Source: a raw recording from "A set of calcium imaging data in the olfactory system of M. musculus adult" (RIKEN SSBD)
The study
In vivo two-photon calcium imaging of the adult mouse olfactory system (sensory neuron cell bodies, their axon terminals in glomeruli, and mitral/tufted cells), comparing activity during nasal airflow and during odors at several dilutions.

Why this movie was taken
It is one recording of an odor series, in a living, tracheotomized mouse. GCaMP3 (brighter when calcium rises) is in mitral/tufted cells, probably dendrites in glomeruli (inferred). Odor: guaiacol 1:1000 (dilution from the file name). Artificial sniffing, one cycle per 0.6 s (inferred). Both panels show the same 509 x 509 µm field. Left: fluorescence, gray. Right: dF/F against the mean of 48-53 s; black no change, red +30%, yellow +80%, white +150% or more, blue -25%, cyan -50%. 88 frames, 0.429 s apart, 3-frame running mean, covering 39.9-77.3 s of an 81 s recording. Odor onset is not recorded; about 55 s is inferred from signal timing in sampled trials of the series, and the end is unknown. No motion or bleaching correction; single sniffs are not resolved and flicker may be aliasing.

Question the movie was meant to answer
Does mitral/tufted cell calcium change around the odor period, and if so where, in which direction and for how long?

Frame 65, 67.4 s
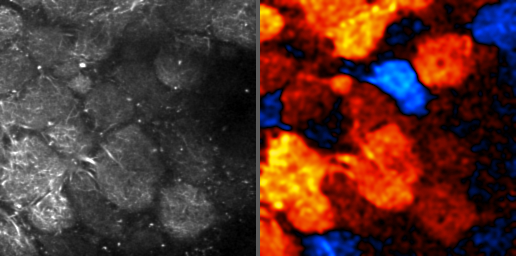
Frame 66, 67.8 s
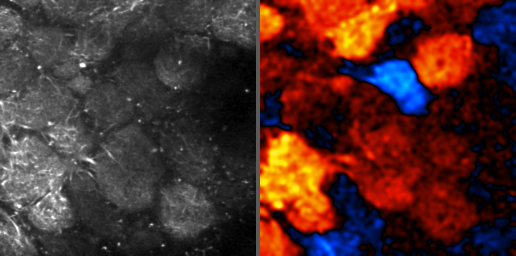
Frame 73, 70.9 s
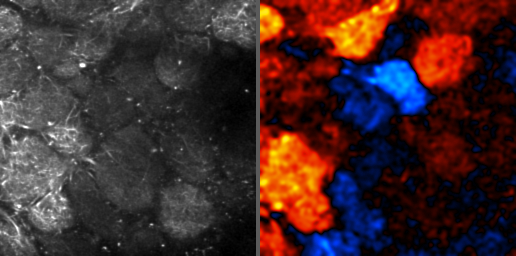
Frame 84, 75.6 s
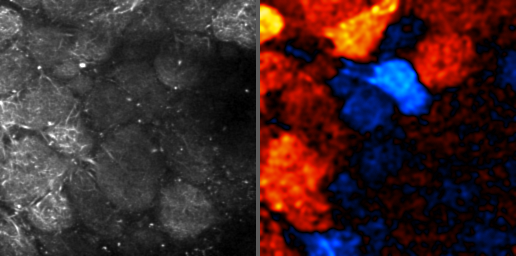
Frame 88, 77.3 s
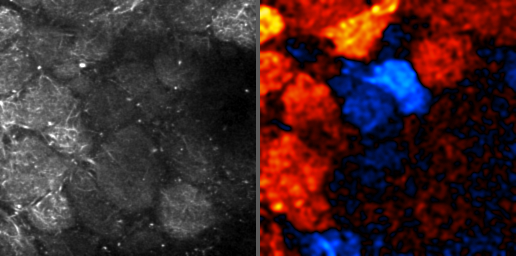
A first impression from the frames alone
A strongly driven glomerulus climbs again for about 8 s after the probable odor end. Seen: calcium falls from about +125% to +48% by about 68.2 s, then climbs to about +87% by 76.4 s while most other raised glomeruli decline. It is clear in one other trial and only levels off in another. Inference: if residual odor falls slowly, a very sensitive receptor population in depolarization block could recover firing as concentration drops, giving a paradoxical rise. Loss of inhibition is the main alternative. This predicts that its response is larger at a weaker dilution.

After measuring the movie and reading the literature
A glomerulus brightens again after the odor ends
After a strong smell apparently stops, two of 22 measured clusters of nerve-cell branches in one field of a mouse's smell center slowly become more active again for about eight seconds, in two of three repeats, for a reason these recordings cannot settle.

The cause is untested: no other dilution, sensory-terminal recording, drug or stimulus clock was available. What is seen is narrow. Two of 22 measured regions, both at the left edge, rise by more than 15 points after the inferred end of guaiacol, in 2 of 3 repeats of one field. In trial 1 none does.

The corner glomerulus responds very strongly, fades through the odor, reaches +48% at 68.3 s and climbs to +85% by 76.4 s over its whole profile, as the first reader said. Fast glomeruli collapse at 67.4-68.7 s, the only sign of odor end. The gain in the inner region is 29 points, against at most 2.2 in baseline; trial 3 gives 40 and trial 1 gives 2. A neighbor gains 19 in both rising trials. The large lower-left glomerulus falls about 30 in all three.

Movement in the plane, baseline scaling and the running mean do not make this rise: landmarks shift by at most 0.15 pixel, absolute brightness rises, and a 3-frame mean cannot create a later ramp. Fine structure stays correlated at about 0.967, slightly less than the 0.983 of trial 1, so a small axial shift is not formally excluded.

The reader's depolarization block (about 10%) is neither shown nor excluded. Late in the odor the glomerulus still follows sniffs, seen through aliasing, at nearly its post-odor phase, which argues against full block. In trials 1 and 2 a sniff-frequency component remains after odor; in trial 3 it is not separable from noise. It does not grow with the rise. I lean to slow release of a brake inside the bulb (about 40%), then recovery of adapted sensory neurons under lingering odor (28%), feedback or persistent firing (15%) and artefact (7%). Of seven strongly fading glomeruli only two clearly rise, so fading is not enough. Evidence against my reading: the rise is slower than the collapse of the fast glomeruli, trial 1 has the same collapse without it, and the neighbor's trial 3 component stands out, so its rise may not be free of sniff drive. An apparent trial-order link with other glomeruli was at chance (6 of 21) and is withdrawn.

The nearest paper opened, PMC13066794, reports post-odor glomerular patterns anticorrelated with odor patterns and leaves the mechanism open. What may be new is a second rise in a glomerulus the odor itself excited. The source paper and its figures could not be read.

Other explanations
(A) RECOVERY OF ADAPTED SENSORY NEURONS under lingering odor, about 28%. For: both rising glomeruli faded strongly in odor; slow glomeruli stay raised to 77 s; the corner glomerulus keeps a component at the aliased sniff frequency after offset in trials 1 and 2 (0 of 25 other frequencies as large over the whole post-odor window). Against: that component does not grow with the rise; other fading glomeruli do not rise. (B) DEPOLARIZATION BLOCK, the reader's reading, about 10%. For: a large onset, fading, then a rise as odor presumably clears. Against: late in odor the corner glomerulus still shows about 5.5 points at the sniff alias, with phase only about 30-45 degrees from post-odor, so full block or inversion is not seen; trial 1 lacks the rise. Partial block is not excluded, and the dilution prediction is untested. (C) CORTICAL FEEDBACK or persistent firing, about 15%; nothing here tests it. (D) ARTEFACT, about 7%: axial shift, scattered light, breathing. In-plane drift is at most 0.15 px; structure stays at r 0.966-0.967 although slightly below trial 1's 0.983; the rise follows the odor-response pattern (r 0.70 and 0.82). A small axial shift is not formally excluded.

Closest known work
PMC13066794 (opened in passages), the nearest: mitral/tufted glomerular dendrite imaging in awake mice; post-odor (OFF) patterns anticorrelated with odor patterns, lasting seconds to about a minute; release of inhibition, adaptation or feedback proposed, not tested. Same: glomeruli active after offset, cause open. Left as new: a glomerulus strongly excited by the odor fades and then climbs again, in some repeats only; its paper stresses suppression of odor-excited glomeruli after offset. PMC7198493 (opened in passages): sensory neurons lacking OMP are silenced by sustained depolarization, controls keep a steady rate under repeated odor; cells, not glomeruli or offset. PMC4585128 (opened in passages): 30 s odor habituates glomeruli for minutes, largely peripherally; slower than 8 s. PMC8059884 (opened in passages): glutamate on mitral/tufted dendrites with slow decays after offset and slow rises during odor; no second rise in what I read. PMC3610170 (opened in passages): apparent offset responses from sniff bursts; unlikely here if sniffing is artificial and fixed. PMC7335155 (opened in passages): nothing relevant to offset in what I read. PMC4863144 (opened, no match for the words searched).

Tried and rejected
Drift at the cut edge: at most 0.15 px. F0 effect: absolute signal rises. Scattered light: the change just outside is 3-5 times smaller, though not zero. Running mean: a 3-frame mean of a step makes no later rise, and it blurs time by one frame only; the movie stops at 77.3 s, so the end of the rise is not seen. dF/F projection to color was avoided by using the gray panel; that panel is lightly smoothed and in fixed contrast. Chance: see baseline nulls. Trial-order link with other glomeruli: rejected, at chance (6 of 21). Sniff-locking after odor in trial 3: not separable from other frequencies (4 of 25 as large). In the neighbor the component is low in trials 1 and 2 but 1.3 in trial 3, above all 25 other frequencies, which goes against calling its rise free of sniff locking. The 3-frame mean weakens the alias about five-fold (my calculation). In the main movie the last second is discounted: the corner glomerulus drops from 106 to 88 while its neighbor jumps from 32 to 42.

